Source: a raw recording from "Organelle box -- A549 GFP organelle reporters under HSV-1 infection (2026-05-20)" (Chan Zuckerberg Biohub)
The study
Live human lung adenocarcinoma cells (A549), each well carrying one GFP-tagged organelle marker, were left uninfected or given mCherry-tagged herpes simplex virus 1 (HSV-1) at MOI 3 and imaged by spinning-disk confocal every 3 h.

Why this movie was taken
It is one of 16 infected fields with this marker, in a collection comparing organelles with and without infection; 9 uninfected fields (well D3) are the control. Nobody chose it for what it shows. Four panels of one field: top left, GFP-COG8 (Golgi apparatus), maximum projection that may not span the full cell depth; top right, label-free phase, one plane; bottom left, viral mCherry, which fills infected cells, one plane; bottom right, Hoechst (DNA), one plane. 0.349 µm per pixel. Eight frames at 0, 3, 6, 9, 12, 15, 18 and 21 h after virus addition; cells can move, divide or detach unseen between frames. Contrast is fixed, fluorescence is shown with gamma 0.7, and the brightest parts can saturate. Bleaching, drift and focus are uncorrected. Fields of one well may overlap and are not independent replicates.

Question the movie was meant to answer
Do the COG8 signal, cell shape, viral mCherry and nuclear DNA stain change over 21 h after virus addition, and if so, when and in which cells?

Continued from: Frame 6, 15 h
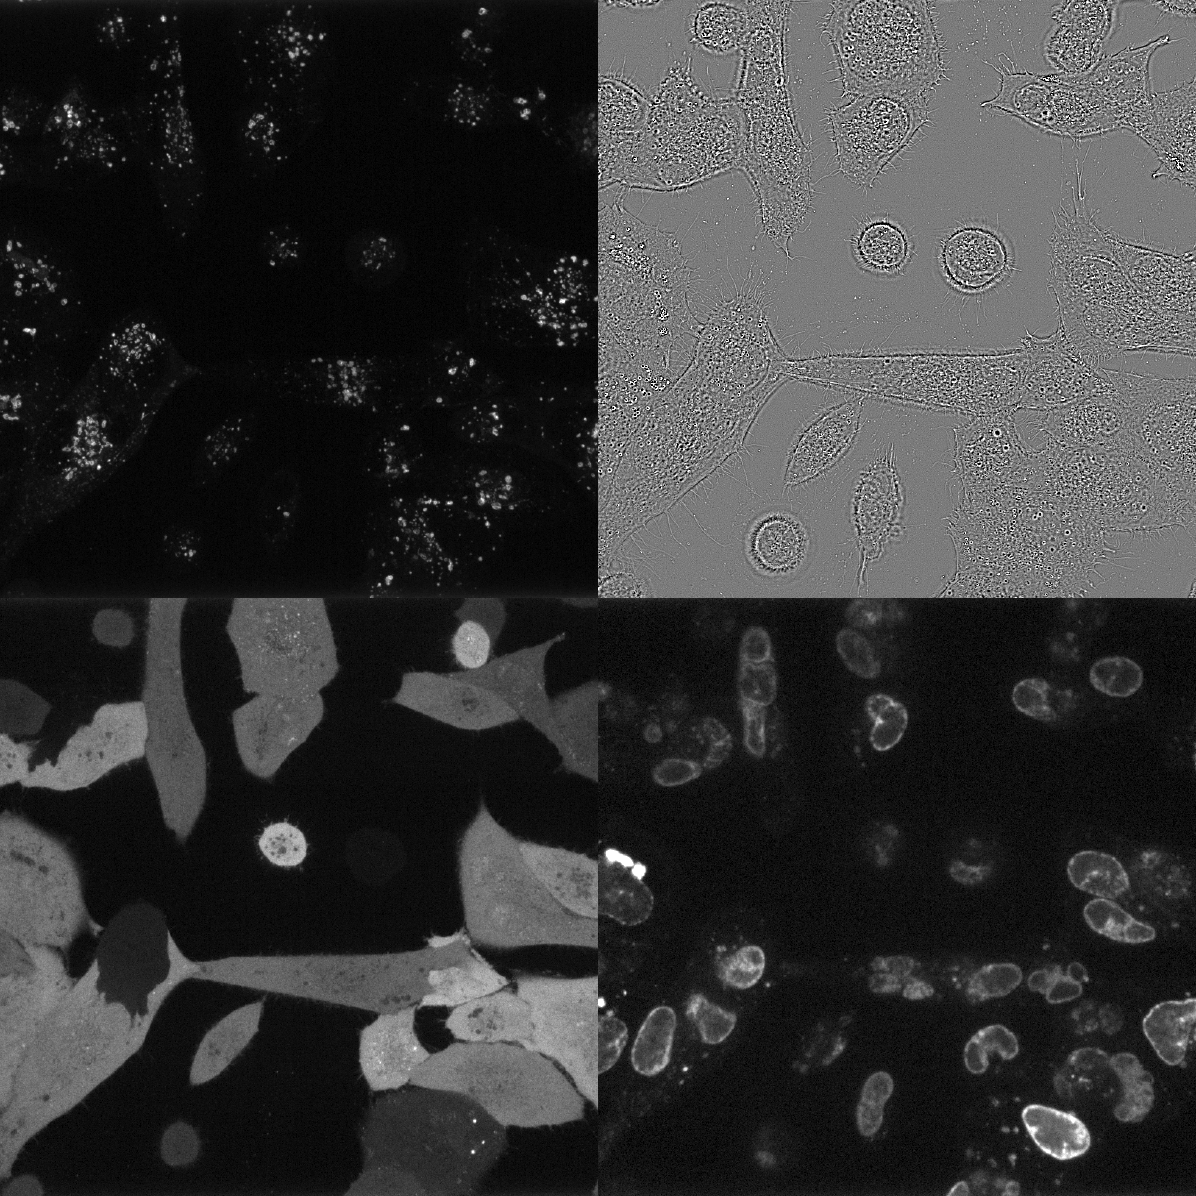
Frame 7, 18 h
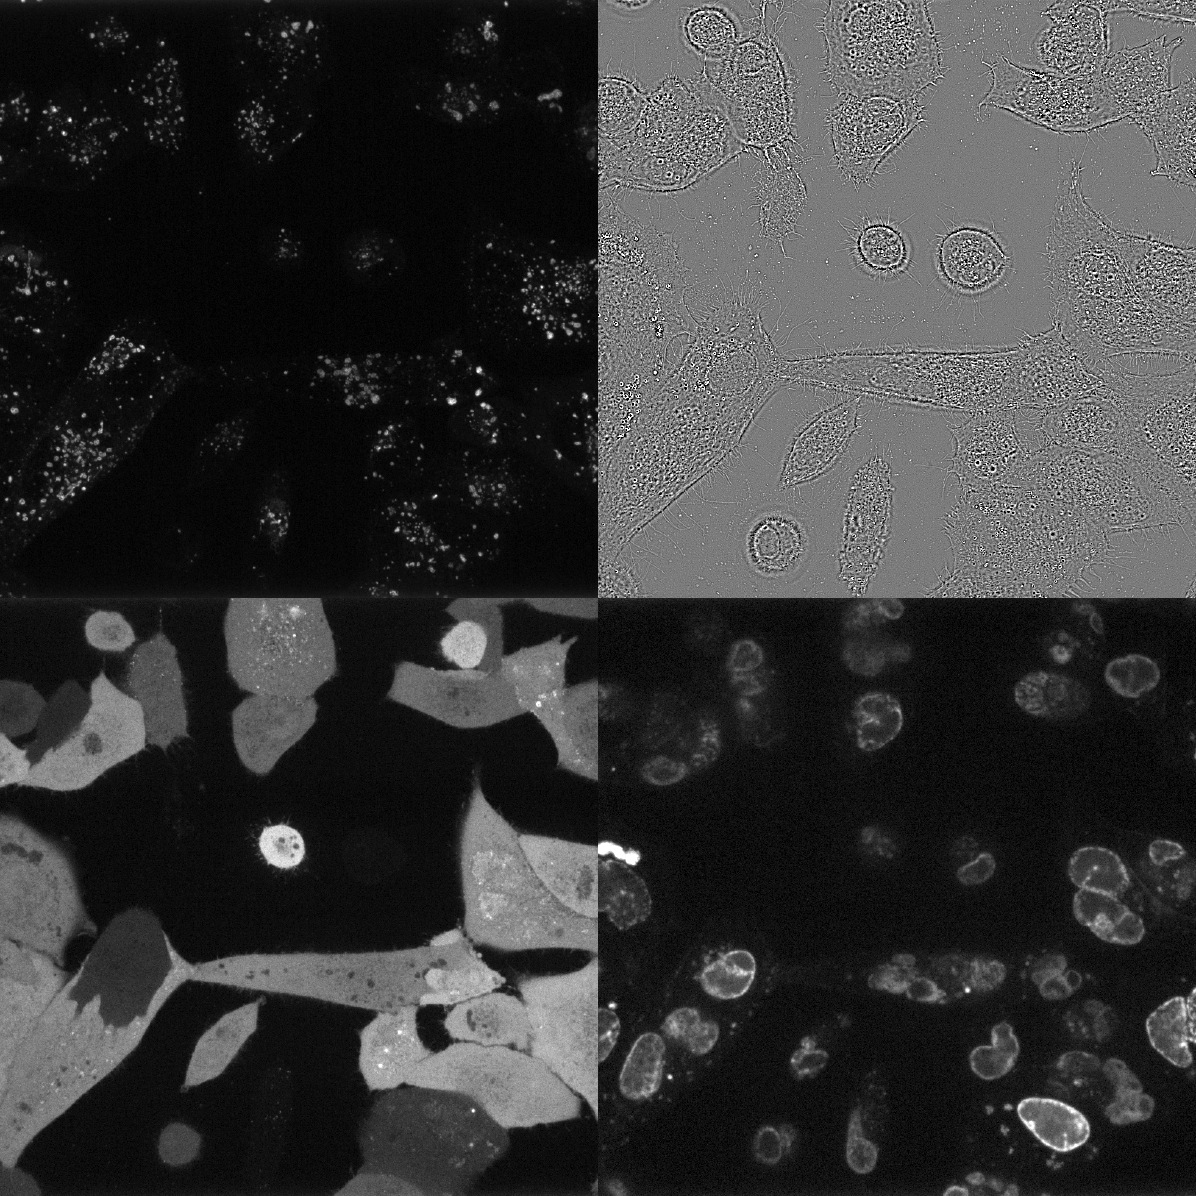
Most cells are now in late infection but still intact, building up viral mCherry while remodelling nuclei and membranes. In the right-hand triangular cell, mCherry gathers into patches within two rimmed nuclei, in their Hoechst-poor interiors. This fits viral protein accumulating where replication compartments have displaced chromatin, although the tagged protein is unnamed. In the small round cell, mCherry-excluding spots become fewer and larger, and similar ones grow along the long spindle. Swelling or merging vacuoles are likely.

The long spindle's nuclear lobes now form one tighter cluster with coarse COG8 clumps among them, strengthening the case for fusion, though sharp mCherry borders still isolate its bright neighbour and the dim left-hand cell.

The tall upper-left cell shortens from both ends, crowding its row of nuclear lobes and COG8 puncta into a compact body. Its lower end leaves a textured, almost mCherry-free patch joined by fibres, probably an adherent remnant.

COG8 moves in opposite ways in two neighbours. The peanut-nucleus cell, still almost mCherry-negative, has respread and regained a COG8 cluster, so its fading was reversible or focal. The lower round cell loses nearly all its puncta while keeping its mCherry, either true Golgi loss or a shift out of the imaged depth. The larger round cell remains barely positive.

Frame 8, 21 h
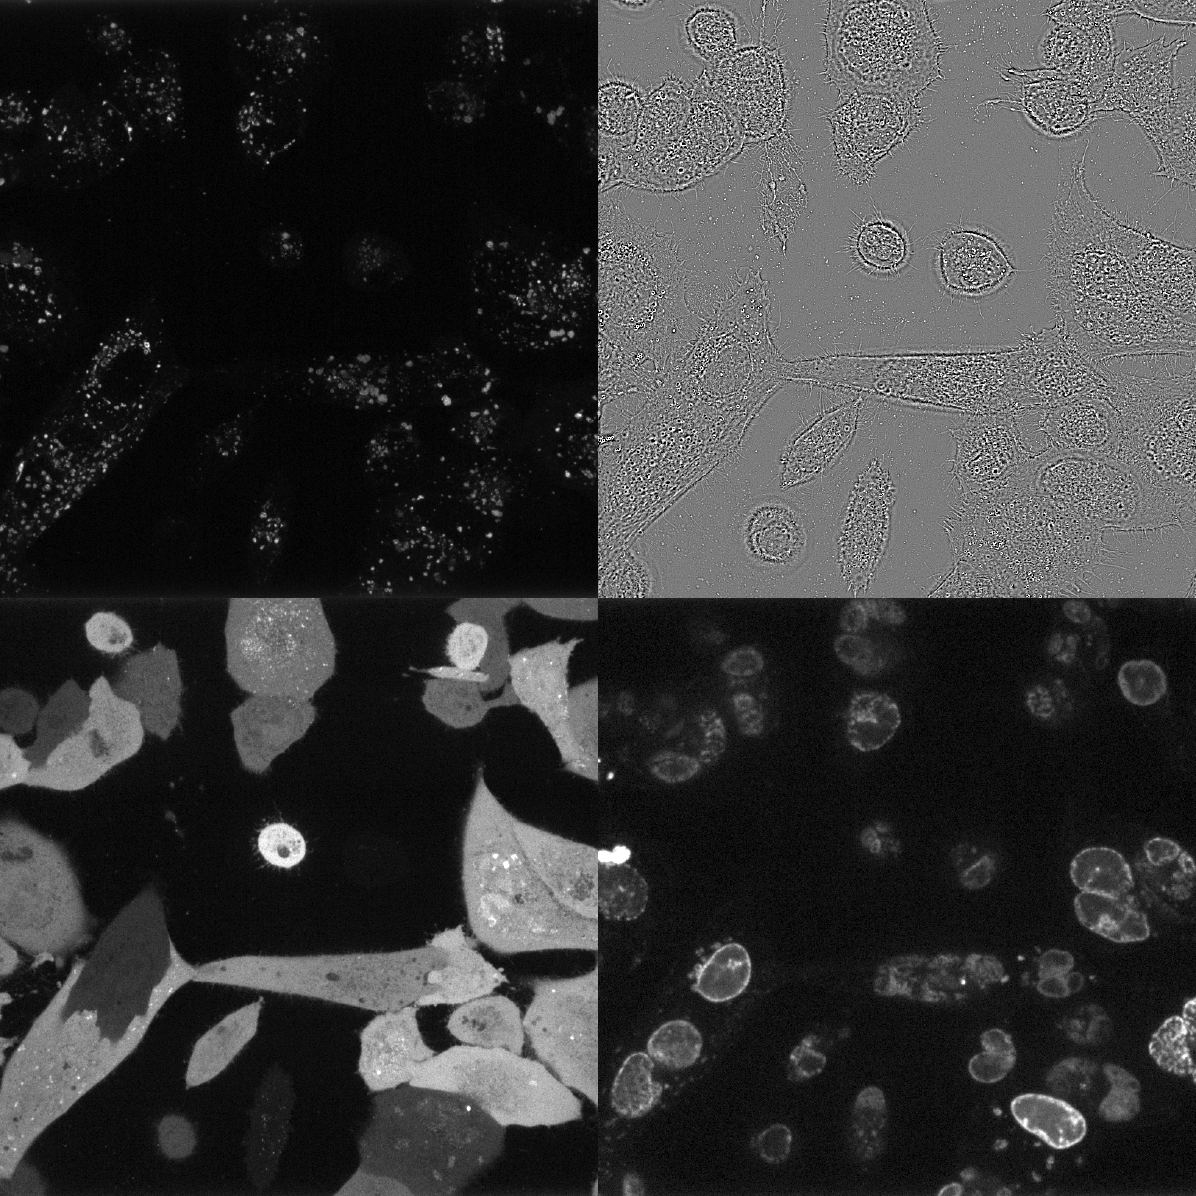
By 21 h the infection has reached even the slowest cells, while the most advanced keep remodelling without general lysis. The peanut-nucleus cell finally fills with weak mCherry while its COG8 puncta remain grouped, so it was a very late starter. The larger round cell is now the clearest holdout. In the right-hand triangular cell, the mCherry patches inside the rimmed nuclei become brighter and coarser, consistent with viral protein still accumulating in the chromatin-poor interiors.

Retraction resumes locally, probably through actomyosin tension and failing adhesions. The elongated upper-right cell pulls in to a compact body, its COG8 dimming around chromatin that was already coarsely clumped at 18 h. A cell at the left edge withdraws, leaving mCherry-bearing fragments, and its dim neighbour extends a tapered tip. The upper-left patch thins into vesicles and strands with mCherry specks and no nucleus, favouring an adherent remnant.

COG8 puncta spread along the lower-left cell, extending Golgi dispersal, and the lower round cell still shows almost none. The long spindle's lobes now form one granular mass, consistent with fusion, tight packing or nuclear breakdown. Its sharp mCherry borders persist, so any fusion stays local. A right-edge nucleus changes from rimmed to coarsely granular, possibly late chromatin reorganisation or a focal shift.

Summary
A549 cells keep their Golgi, reported here by COG8, compact beside the nucleus; in this field HSV-1 infection goes with its lasting dispersal. Margins draw in at 3 h, and by 6 h most cells have contracted and many bleb, although only four clearly express viral mCherry. Viral expression reaches well over half of the cells by 9 h and nearly all by 12 h. COG8 scatters over the same period, sometimes before the reporter, as HSV-1 is reported to do to Golgi in other epithelial cells (PMC5572415), while nuclei gain stained rims and darker interiors, probably because viral replication compartments displace chromatin (PMC6832731). Right-hand cells respread by 9 h and the small oval cell by 15 h, yet COG8 stays scattered, so sustained contraction is not needed for dispersal. From 15 to 21 h vacuole-like spaces grow, mCherry collects inside two chromatin-poor nuclei of one cell, a few cells retract and possible fusion stays local. Most cells remain intact, without general lysis.

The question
Largely answered. All four readouts change, and two uninfected fields show no mCherry, general contraction or lasting COG8 dispersal. Cell shape changes first: cover falls from about 90% of the field at 3 h to under two-thirds at 9 h, then recovers only slightly (about 70% at 21 h), whereas the uninfected fields fill almost completely. mCherry is clear in four cells at 6 h, spreads by 12 h, and fills the peanut-nucleus cell only at 21 h. COG8 scatters in some cells at 6 h and in most by 12 h; its summed bright signal halves by 6 h and falls to about a quarter by 21 h, while uninfected fields hold steady or rise, so bleaching alone is an unlikely cause. Nuclear rims become common at 9–12 h, though lobed nuclei were present at 0 h. No mitosis is seen here, while the uninfected fields divide and gain nuclei. Limits are a control from another well, whose inoculum handling is not stated, three-hour gaps, reporter lag, focus, and imaged depth; COG8 alone cannot separate Golgi fragmentation from COG8 relocating to other membranes.

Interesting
1. Contraction precedes clear mCherry in most cells. It recurs in a second infected field of this well and is absent from two uninfected fields, so it goes with the infected well; whether entry, early viral genes or the inoculum itself causes it is uncertain. Mock inoculum, UV-inactivated virus and a ROCK inhibitor, imaged every few minutes, would separate these.

2. Reporter level does not track cell remodelling. The dim left-hand cell and the weakly positive lower sheet cell have among the most strongly rimmed nuclei at 21 h, and the larger round cell scatters COG8 while its weak mCherry fades. Late onset, restricted late expression or poor translation could explain this; onset of HSV-1 expression can differ by over 3 h between cells under a common protocol (PMC5671993). I am moderately confident in the mismatch; round cells may also shift in focus. Staining ICP4, ICP8 and a late glycoprotein in the same cells would test it.

3. The tall upper-left profile at 9 h and the long spindle at 12 h each take the place of two cells, with uniform mCherry and several nuclear lobes by 12 h, yet sharp mCherry borders persist beside the spindle. Local fusion is possible, but parent cells may already have had lobed nuclei, or one may have moved away. Mixing two differently labelled cell populations, or using gB-deficient virus, would test this.

4. From 15–18 h the right-hand triangular cell's mCherry collects in Hoechst-poor parts of its rimmed nuclei and brightens by 21 h. Viral protein accumulating in replication compartments is likely; ICP8 staining would test it.

